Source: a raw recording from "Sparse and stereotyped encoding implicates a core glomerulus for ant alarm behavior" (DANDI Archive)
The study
The authors image odour-evoked calcium signals in the antennal lobe, the brain's first smell centre, of living clonal raider ants (Ooceraea biroi). They ask how alarm pheromones are represented across its glomeruli, and how alike this is between individuals.

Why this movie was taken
It is one of many recordings made with alarm pheromones, general odorants or a paraffin oil control, and belongs to the general odorant set. A 60-day-old adult worker received 48% ethylpyrazine from 2.3 to 7.3 s. Olfactory sensory neurons express GCaMP6s, which brightens as calcium rises; their axons end in the glomeruli. Right antennal lobe, two-photon; stated orientation up lateral, right anterior, but the picture may be rotated or mirrored. Left panel: fluorescence. Right panel: rise over the first two volumes, black (0% or less) to white (+505%); falls are not shown. Each frame is a maximum projection of 8 of 33 planes (35-140 µm deep, 15 µm apart), so depths overlap. 40 volumes, about 1.2 s apart, 0 to 47.18 s; 0.385 µm per pixel. Sideways movement was cancelled plane by plane; depth drift and bleaching were not. Movement can cause speckle, patches or bright edges at right. The recording was not chosen for its content and may be uneventful.

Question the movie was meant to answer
Does fluorescence in the antennal lobe change around the odour, and if so where, when and for how long?

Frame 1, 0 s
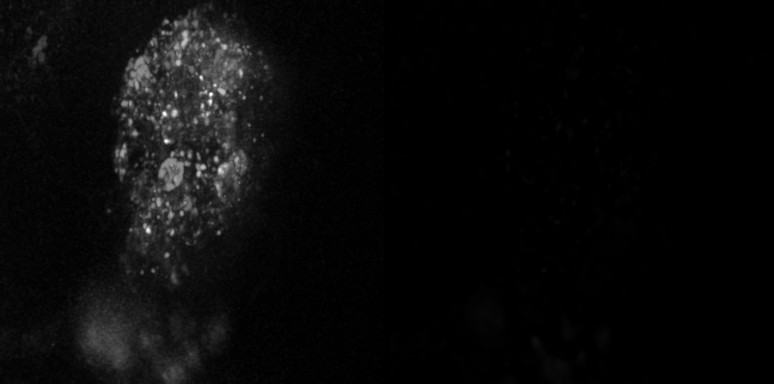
The antennal lobe is at rest, about two seconds before the odour arrives. In insects, each olfactory sensory neuron in the antenna generally uses one odorant receptor type, and axons sharing a receptor converge on the same glomerulus, where they synapse onto projection neurons and local interneurons. Ants have expanded this system to hundreds of glomeruli. Only sensory axons carry GCaMP6s here, so the signal reports calcium entering their terminals, mostly through channels opened by arriving spikes: the input to the lobe rather than its output.

The terminals already outline an oval lobe packed with puncta and compact patches, including a sharply bounded, probably glomerular neuropil near its middle. This resting fluorescence reflects indicator amount, terminal density and basal calcium together, so a brighter patch need not be a more active one. Some puncta may be axon bundles or indicator aggregates, and the blurred glow beyond one end of the lobe cannot be assigned to glomeruli. Rise is almost absent, as expected for a volume that helps define its own baseline.

Ethylpyrazine will test which sensory channels its molecules recruit. A receptor-driven response should raise calcium in particular glomeruli, time-locked to the pulse, whereas depth drift should shift many structures together.

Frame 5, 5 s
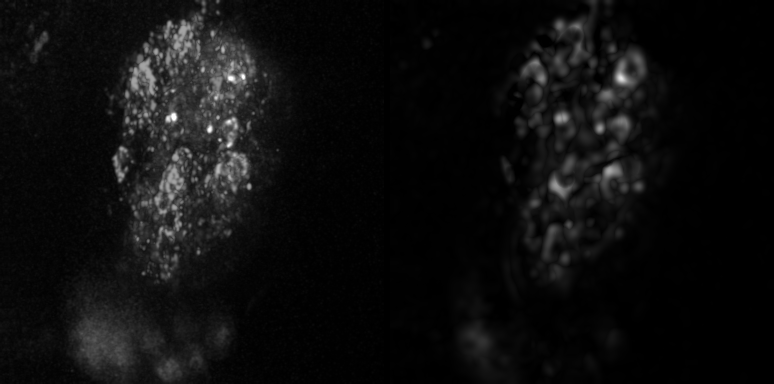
The brain shifts inside the head partway through the ethylpyrazine pulse, in the same volume in which the strongest rise appears, so calcium and movement begin together. The lobe looks much the same in the first volume after odour onset. One volume later, about 2.5 s into the pulse, its interior is abruptly replaced: the sharply bounded central neuropil gives way to an elongated patch, different puncta and glomerulus-like patches appear, and the oval outline largely stays. Calcium influx would brighten existing terminals rather than exchange one anatomy for another, so other depths have probably moved into the imaged planes. Rings and crescents of rise across the whole lobe fit that, as displaced edges would produce them.

One ring is already stronger than all the others. It encloses a glomerulus-sized neuropil at the lobe margin, on the stated lateral-anterior side, where the volume before showed almost no rise. Ethylpyrazine could be driving its terminals, or the shift could have brought it into view. The glow outside the lobe rises at odour onset, before the shift, without assignable glomeruli. Muscle contraction or gut movement may have pushed the brain; one coincidence does not show that the odour provoked it.

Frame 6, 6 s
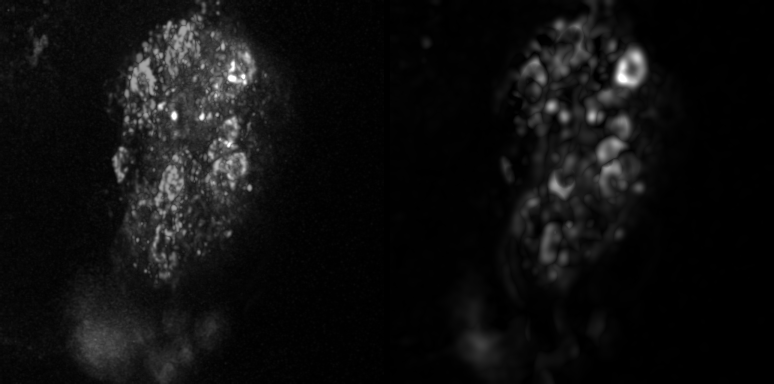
One glomerulus-sized neuropil at the lobe margin, on the stated lateral-anterior side, now stands out as the best candidate for an ethylpyrazine response. Its ring of rise keeps its place and shape but strengthens nearly all the way round, and the fluorescence within it brightens too, about 4 s into the pulse. Many other arcs, such as the crescent beside the central elongated patch, hardly change, so a uniform gain in signal is unlikely. In honeybees and other Hymenoptera, sensory terminals mostly occupy a glomerulus's outer cortex, which could explain a rim of calcium around a dimmer core.

Depth drift remains a rival explanation. Most of the displaced anatomy persists, so the brain has not returned, yet bright central puncta rearrange and a new rounded patch appears beside the large neuropil on the anterior side. Those changes look like further tissue movement, which could also bring brighter terminals into the candidate. A decline after odour offset without another anatomical switch would favour calcium.

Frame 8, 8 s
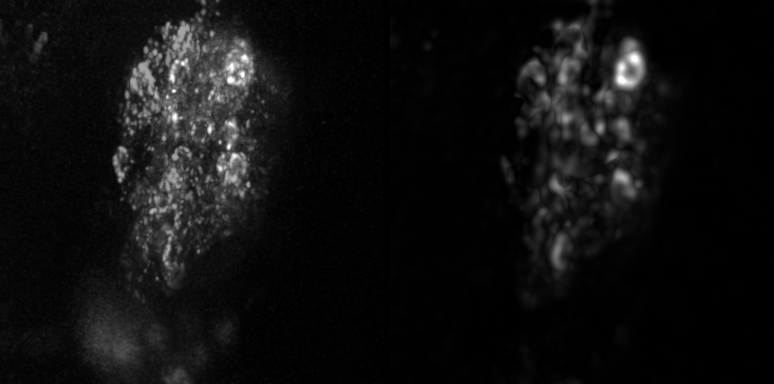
The candidate glomerulus at the lateral-anterior margin goes on strengthening into the first second after the ethylpyrazine ends, while the tissue around it keeps moving. Averaged over the neuropil, its rise grows from about 155% to 180% in the two volumes since 6 s, whereas the rounded patch beside the large anterior neuropil fades within one volume. A new ring-like neuropil emerges posterior to the candidate, and the central elongated patch breaks into scattered puncta. These exchanges of anatomy point to continuing depth drift, not to glomeruli switching on and off.

Calcium still building in the candidate's terminals could explain why it outlasts its neighbours, and persistence this soon after the odour is expected because GCaMP6s decays slowly. However, its own puncta also change, from a few intense spots to a broader ring, and a dimmer extension of rise grows on its lateral side. The plane through it has therefore probably shifted too. The rise in the glow outside the lobe largely disappears, weakening any case for a sustained response there.

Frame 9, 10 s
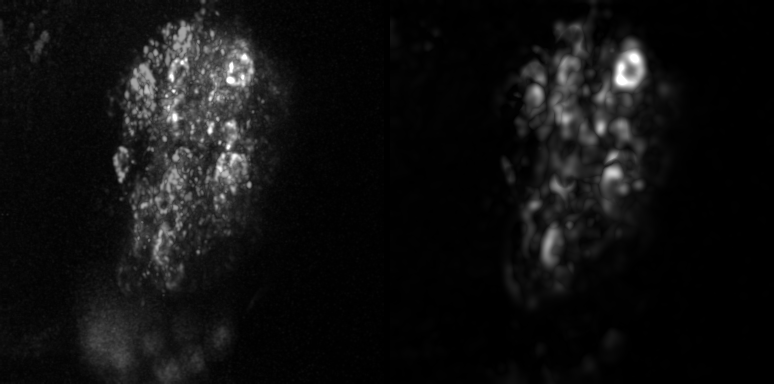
The candidate glomerulus is still gaining signal about 2.4 s after the ethylpyrazine ended: its mean rise passes 200%, and every side of the ring strengthens around the same dimmer core. Fast calcium clearance after the odour would probably have begun to dim it by now. Sensory neurons that keep firing, odour lingering around the antenna, or slow GCaMP6s kinetics after a large load could each keep calcium high, but terminals carried into the imaged planes by drift could also add to the gain. A steadier recording from the same ant, with the same odour, supports calcium: this glomerulus climbs there too for several seconds after the pulse, while the surrounding anatomy holds.

The brain seems to be moving more slowly, because the central crescent and most patches keep their places. It has not settled: a compact rounded patch of rise emerges at the posterior margin, the medial elongated neuropil gains a clearer outline, and the large anterior neuropil gains rise on one side. Such scattered, partial gains after the pulse look more like residual depth drift than delayed recruitment of several receptor channels.

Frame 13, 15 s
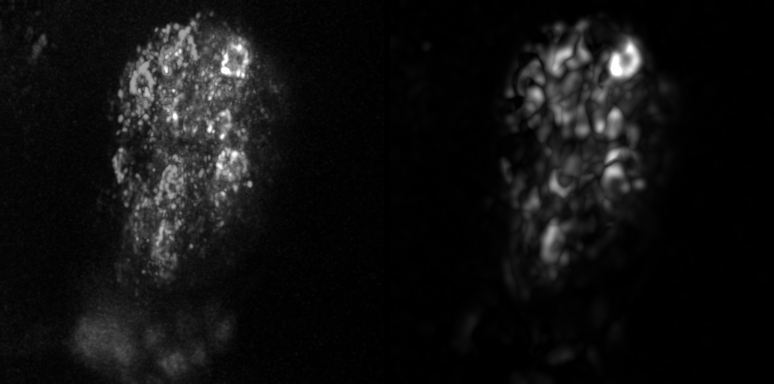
The candidate glomerulus reaches a plateau and stays there more than 7 s after the ethylpyrazine ended, until the brain moves again. Its mean rise levels off near 220% by 11-13 s. Parts of the ring sit at the top of the display range, but its fluorescence is level as well. Brief calcium influx followed by passive clearance should have dimmed GCaMP6s by now, so its sensory terminals are probably still being driven, perhaps by lingering odour, although drift may have left brighter terminals in a place that was dim at baseline. A plateau does not by itself favour drift: in the steadier recording from this ant the same glomerulus is also near its plateau by this time.

Drift first continues slowly: the posterior patch opens into a ring around a dark core, and a faint outline at the medial end fades. In the last volume the candidate jumps laterally by about 3 µm, its ring narrows and dims on the anterior side, and new branching patches of rise replace the lateral ring-like neuropil, while the large anterior neuropil barely moves. The tissue has probably tilted or deformed, so that dimming cannot be read as calcium decay. A second movement this late suggests spontaneous body motion, weakening the link between odour and movement.

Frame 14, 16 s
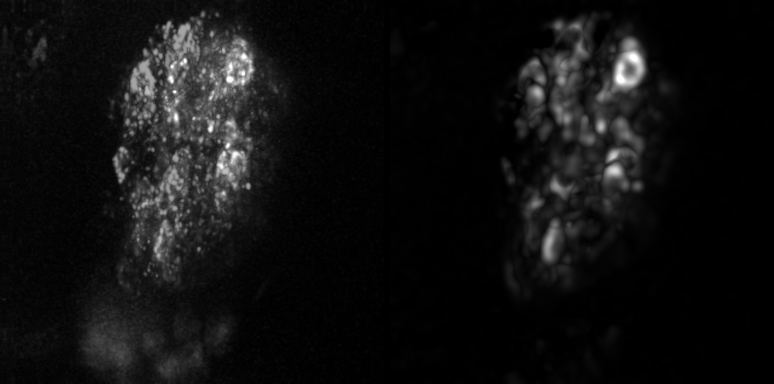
The brain partly springs back within one volume, so the jump just before looks like a brief deformation of the tissue. The candidate glomerulus moves medially again, its ring of rise evens out on the anterior side, and a dimmer cap reappears on its lateral flank. The branching patches in the lateral lobe shrink to fainter fragments, while the large anterior neuropil again barely moves. This uneven, reversible motion suggests a short muscle contraction or a pulse of fluid pressure bending the lobe, although none of those is visible here.

The recovery confirms that the candidate's one-sided dimming was not calcium clearance. Its ring remains strongly elevated nearly 9 s after the ethylpyrazine ended, though its brightest limb is slightly weaker. That small drop coincides with movement and a rearrangement of its puncta, so it is not evidence of decay. Farther medially, the elongated neuropil gains a sharper outline of rise, probably from a small change in depth rather than late recruitment.

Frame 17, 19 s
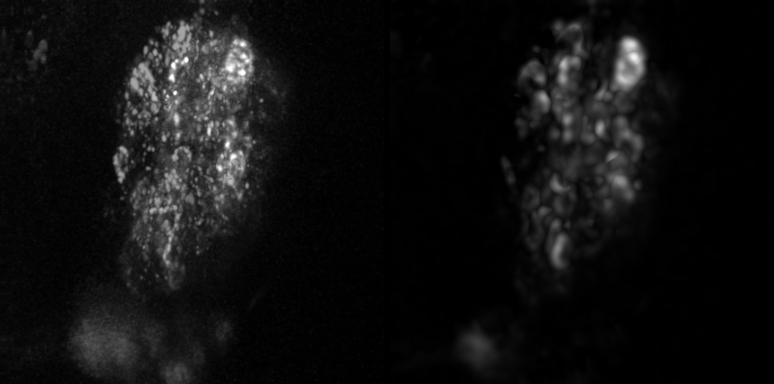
The brain shifts once more within a volume, then largely settles, so the candidate glomerulus's partial loss of rise follows movement rather than calcium clearance. By 17 s its ring of rise weakens, its core begins to fill, and it merges with the lateral cap, while its fluorescence stays about the same. Over the next two volumes its strength changes little while the core fills further. Clearance from terminals should dim the fluorescence progressively in place; a step in rise with a change of shape suggests another optical section through the same neuropil, compared with a different patch of baseline.

The rest of the lobe agrees. The large anterior neuropil, which barely moved before, loses much of its rise over this volume and the next; the medial elongated neuropil moves medially and dims, and the central elongated patch gives way to a smaller ring-like profile. The glow outside the lobe rises too, but wavers and shifts.

The candidate remains elevated about 12 s after the ethylpyrazine ended. Movement explains its changes of shape better than its persistence, because its fluorescence holds through this shift; firing sustained by lingering odour would do that.

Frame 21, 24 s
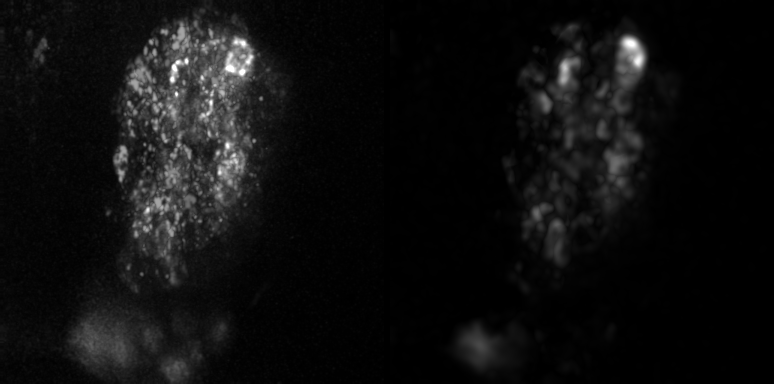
The lobe begins to drift back toward its resting depth, faster in the last volume, and the candidate glomerulus stays bright in its new section. Its medial part gradually loses rise while its lateral limb brightens, and the last volume sharpens that split, leaving a bright lateral-anterior cap as its fluorescent puncta form a clearer ring around a dark core. Its fluorescence as a whole hardly changes. Axons in one glomerulus usually share a receptor, so fading odour drive or calcium clearance should lower both parts together. Opposite changes fit a slow tilt or change in depth better, although uneven innervation within the glomerulus is possible.

Several weaker patches fade slowly as the lobe returns, as expected if their rise came mostly from displaced anatomy; some calcium clearance or bleaching could add to it. In the last volume the medial elongated neuropil dims, patches just posterior to it gain rise, and the large anterior neuropil's rise spreads. Repeated movement this long after the pulse favours ongoing body motion over an odour-locked cause. The outside glow vanishes and returns, so it shows no sustained response.

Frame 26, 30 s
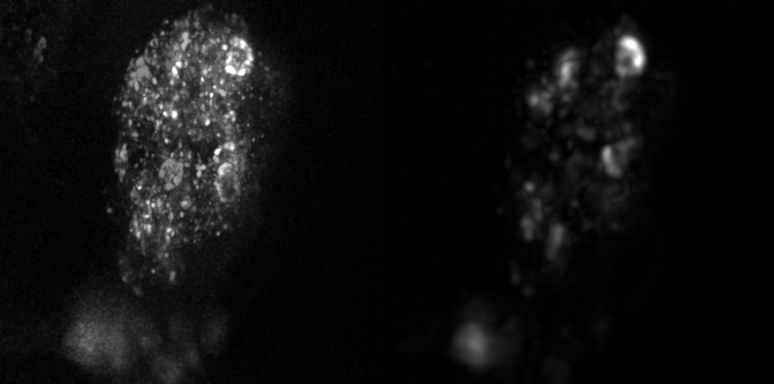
The lobe returns most of the way to its resting depth, rocking once on the way, while the candidate glomerulus stays strongly elevated about 23 s after the ethylpyrazine ended. By 27 s a sharply bounded central neuropil emerges, resembling the one seen at rest, and the large anterior neuropil becomes a crisp ring. Both blur at 28 s and sharpen again by 29 s. Such rapid reversal fits body motion or shifting fluid pressure rather than calcium kinetics.

Diffuse rise through the middle of the lobe falls, as a return toward baseline anatomy predicts. The candidate instead regains a clear ring of rise around a dark core, so one lasting depth offset no longer explains it easily; sustained calcium is now the better reading, although some local tilt may remain. A second site persists with it: a small neuropil capping the large anterior one on its lateral side, with its strongest rise along the posterior edge. In a steadier recording from this ant, the same odour raises these same two neuropils, so this patch is probably a second ethylpyrazine response rather than residual displacement. The outside glow again drops out for one volume and returns.

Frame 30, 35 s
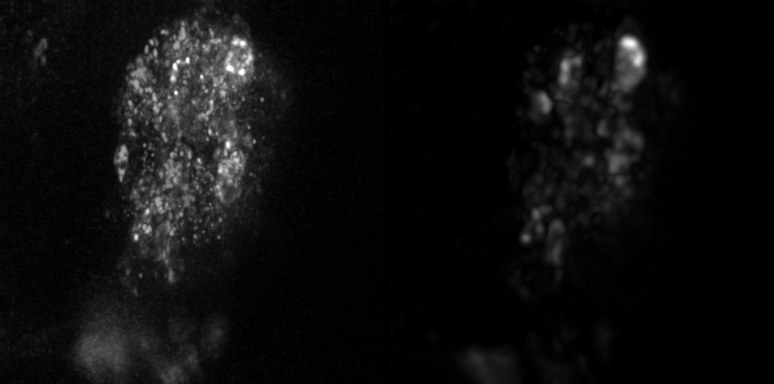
The lobe holds nearly still for about four volumes, giving the best look yet at the candidate glomerulus without movement, and its signal barely changes. From 30 to 34 s its ring of rise falls by only a few per cent, up to about 27 s after the ethylpyrazine ended. Passive clearance of a brief calcium load should be largely over by then, so its terminals are probably held at raised calcium, perhaps by continued firing; a fixed local displacement is the remaining rival. The sharply bounded central neuropil shows little rise meanwhile, suggesting near-resting depth there, though not necessarily at the margin. The smaller neuropil capping the large anterior one keeps its rise too.

By 35 s the brain shifts again: the central neuropil breaks into puncta, the large anterior neuropil changes from a crisp ring to a punctate patch, and the medial elongated neuropil's rise opens into a narrow ring. The candidate's rise becomes a lateral cap with a dimmer medial part, mostly a change of section. Compared with the similar section seen at 24 s, however, it is about a tenth weaker, a first sign of slow decline. The outside glow fluctuates even while the lobe is still, so it probably moves independently.

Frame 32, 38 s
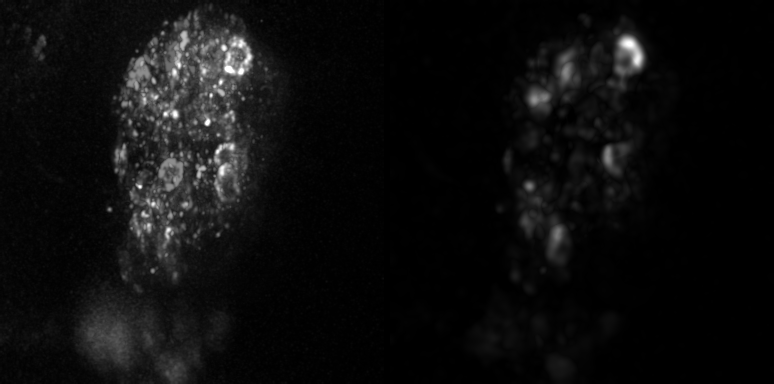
The lobe holds its displaced position for one more volume, then springs back by 38 s toward its near-resting depth. The sharply bounded central neuropil reappears, the large anterior neuropil recovers crisp rims, and diffuse rise through the middle of the lobe drops, all in one volume. This repeats the rocking seen earlier and fits intermittent body motion or fluid pressure, since calcium clearance would not restore an anatomy.

The candidate glomerulus switches with it, from a lateral cap back to a ring around a dark core, strongest on its lateral-anterior side. It therefore remains elevated in both positions about 30 s after the ethylpyrazine ended, which makes one particular displacement a less complete explanation. Because the anatomy closely repeats the still period at 30-33 s, the two can be compared: the candidate's rise is now about 15% lower while fluorescence elsewhere in the lobe has hardly changed. That is what slow calcium decline in its terminals would look like. The rise lining the posterior edge of the small neuropil lateral to the large anterior one also comes back with the resting anatomy, as a second responding glomerulus would. The medial elongated neuropil strengthens as well, probably because its section has changed.

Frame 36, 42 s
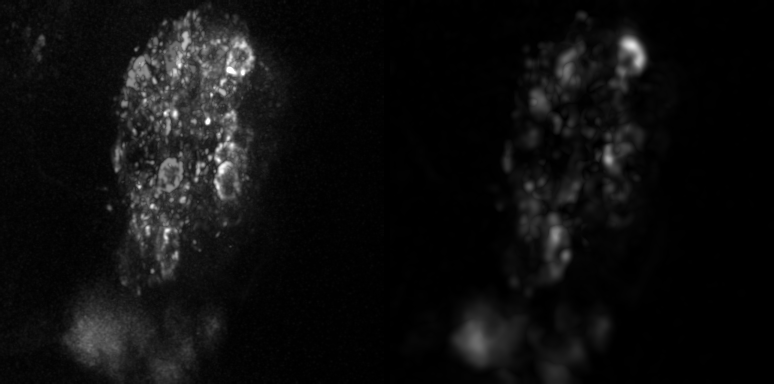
The lobe stays near its resting depth and creeps slightly further, while the candidate glomerulus declines slowly but remains well above baseline about 35 s after the ethylpyrazine ended. The central neuropil remains sharply bounded throughout, and by 42 s the large anterior neuropil closes into a crisp ring, much as it did during the earlier still period. The candidate's mean rise falls by about a tenth over these four volumes and its fluorescence drops with it, continuing the slow decline; only the thinning of its medial side, which comes as the surrounding anatomy creeps, is better read as a new section.

Two other neuropils look like late gains. The medial elongated neuropil and a patch in the posterior-lateral lobe both strengthen at 40 s and weaken again over the next two volumes, the posterior-lateral one to half its peak. At the medial neuropil, rise then extends medially as a fuller outline appears in fluorescence. Two distant patches rising and falling within the same volumes fit a brief change of depth better than recruited terminals. The glow outside the lobe rises, falls and rises again while the central anatomy holds, supporting independent movement there rather than a sustained response.

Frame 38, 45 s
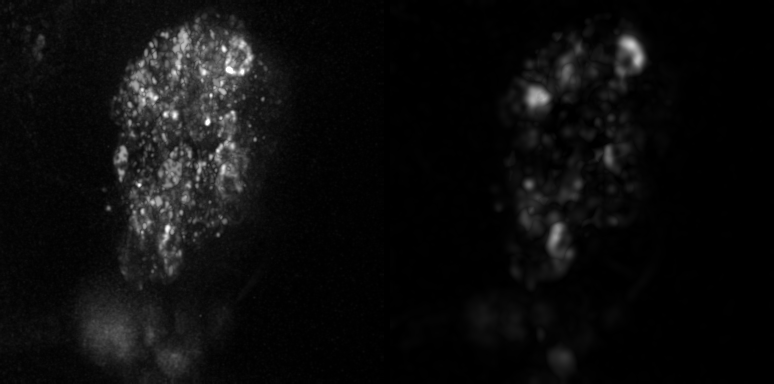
The lobe leaves its near-resting depth again, this time over about two volumes, and the candidate glomerulus weakens but stays elevated nearly 38 s after the ethylpyrazine ended. The sharply bounded central neuropil loosens at 44 s and breaks into puncta by 45 s, while the large anterior neuropil loses its crisp ring. The candidate's rise drops by about a fifth at 44 s, on every side except the posterior one, and then partly recovers, so most of this step is a new section added to its slow decline.

One patch in the posterior-lateral lobe, which had already flared at 40 s, gains rise again over both volumes and becomes the second-strongest signal. Delayed terminal calcium is possible, but the compact neuropil just lateral to it dissolves into puncta at the same time and the earlier gain reversed, so drift is likelier. At the posterior margin, another neuropil becomes a fuller, brighter patch yet loses its rise, as expected if it moves back to where it lay at baseline. The outside glow mostly fades, again showing no sustained response.

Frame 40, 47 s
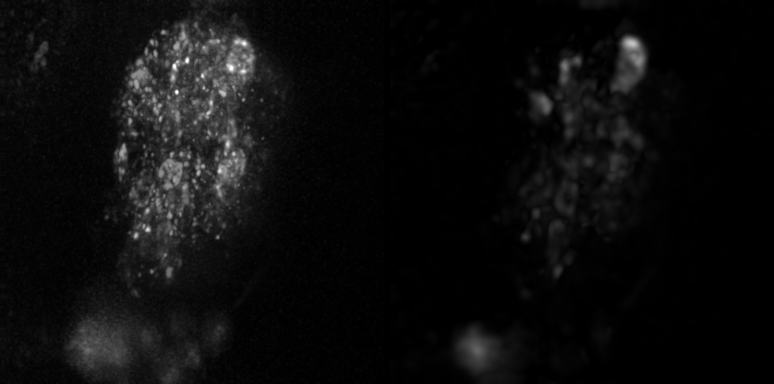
The lobe moves once more in the last volume, and the recording ends with the candidate glomerulus still elevated about 40 s after the ethylpyrazine ended, at roughly half the mean rise it had at 12-13 s. At 46 s the central neuropil regains its sharp outline while most of the rise holds. By 47 s the large anterior neuropil becomes a punctate patch and the medial elongated neuropil loses most of its rise. This uneven change suggests that the lobe tilts or deforms.

The candidate changes from a ring into a filled patch with a dimmer medial extension, probably a new section through it. The posterior-lateral patch shrinks and dims within the same volume, weakening the case for delayed calcium there. The outside glow strengthens, but its history of fluctuation argues against an odour response.

Overall, the candidate rises during the odour, peaks several seconds after it and declines slowly, partly through changes of section but also between volumes with matching anatomy. Movement alone cannot easily explain that, and the same neuropil responds in a steadier ethylpyrazine recording from this ant. Prolonged calcium in its terminals is therefore the best reading, although movement leaves its exact onset, size and decay rate uncertain.

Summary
In insects, sensory neurons that share an odorant receptor generally converge on one glomerulus, so GCaMP6s here reports calcium in the sensory input to each glomerulus. At rest (0 s) the terminals fill an oval lobe containing a sharply bounded central neuropil. At about 5 s, during the ethylpyrazine pulse, different anatomy replaces this view, which shows that the brain moved in depth. In the same volume a lateral-anterior, probably glomerular neuropil becomes the strongest signal, in a ring around a dimmer core. It keeps climbing after the pulse ends at 7.3 s, reaches a mean rise near 220% at 11-13 s, and declines to about 100% by 47 s.

The lobe jumps and partly recovers around 15-16 s, shifts again near 17 s, drifts back toward rest from about 20 s, then rocks between displaced and near-resting positions from about 27 s. Diffuse rise mostly fades as resting anatomy returns. The main neuropil stays bright, and so does a smaller one capping the large anterior neuropil on its lateral side. A steadier recording from the same ant, given the same odour, shows rise in these same two places, which favours prolonged calcium over displacement.

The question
Yes, with limits. Fluorescence changes in much of the lobe around the odour, but most of that follows movement. The likely response is in one lateral-anterior neuropil, with a probable second site beside the large anterior neuropil. The first is detectable at 5 s, about 2.5 s into the pulse, peaks several seconds after it and outlasts the recording, about 40 s after odour offset. Its decline is slow: between 30-33 and 38 s, with closely matching anatomy, its rise drops by about 15% while the rest of the lobe hardly changes. In this ant's other ethylpyrazine recording the same neuropil rises from 6 to 13 s without a comparable jump and persists to 47 s. In its propionic acid recording the matching place stays at or below about 22%. Two other ants given ethylpyrazine also show a sustained response in an anterior neuropil from about 5 s. Movement during the pulse and a two-volume baseline still leave exact onset and size uncertain, and no paraffin oil trial was compared.

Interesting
1. The calcium signal lasts tens of seconds after a 5 s pulse. In Drosophila most sensory-axon responses return to baseline within 20 s, though some outlast the odour (PMC5960692). Sensory neurons may keep firing because this concentrated odour lingers or receptors deactivate slowly. Confidence in prolonged calcium: high; in its cause: low. Recording receptor-neuron spikes while measuring odour at the antenna, over a range of concentrations, would separate the two.

2. The main neuropil's signal often forms a ring around a dim core, also seen in its fluorescence at 38 s. Terminals may occupy an outer cortex, as in honeybees. Confidence in the ring: high; in that anatomy: moderate. Finely spaced optical sections with synaptic and projection-neuron labels would test it.

3. The lobe moves repeatedly, often within one volume, and sometimes returns. The jump during the pulse is not repeated at that time in the same ant's other ethylpyrazine recording, so it is probably not a fixed response to the odour. Muscle contraction, gut movement or fluid pressure could drive it. Confidence in movement: high; in any cause: low. Filming the body and recording muscle activity during imaging, with and without odour, would separate spontaneous from evoked motion.

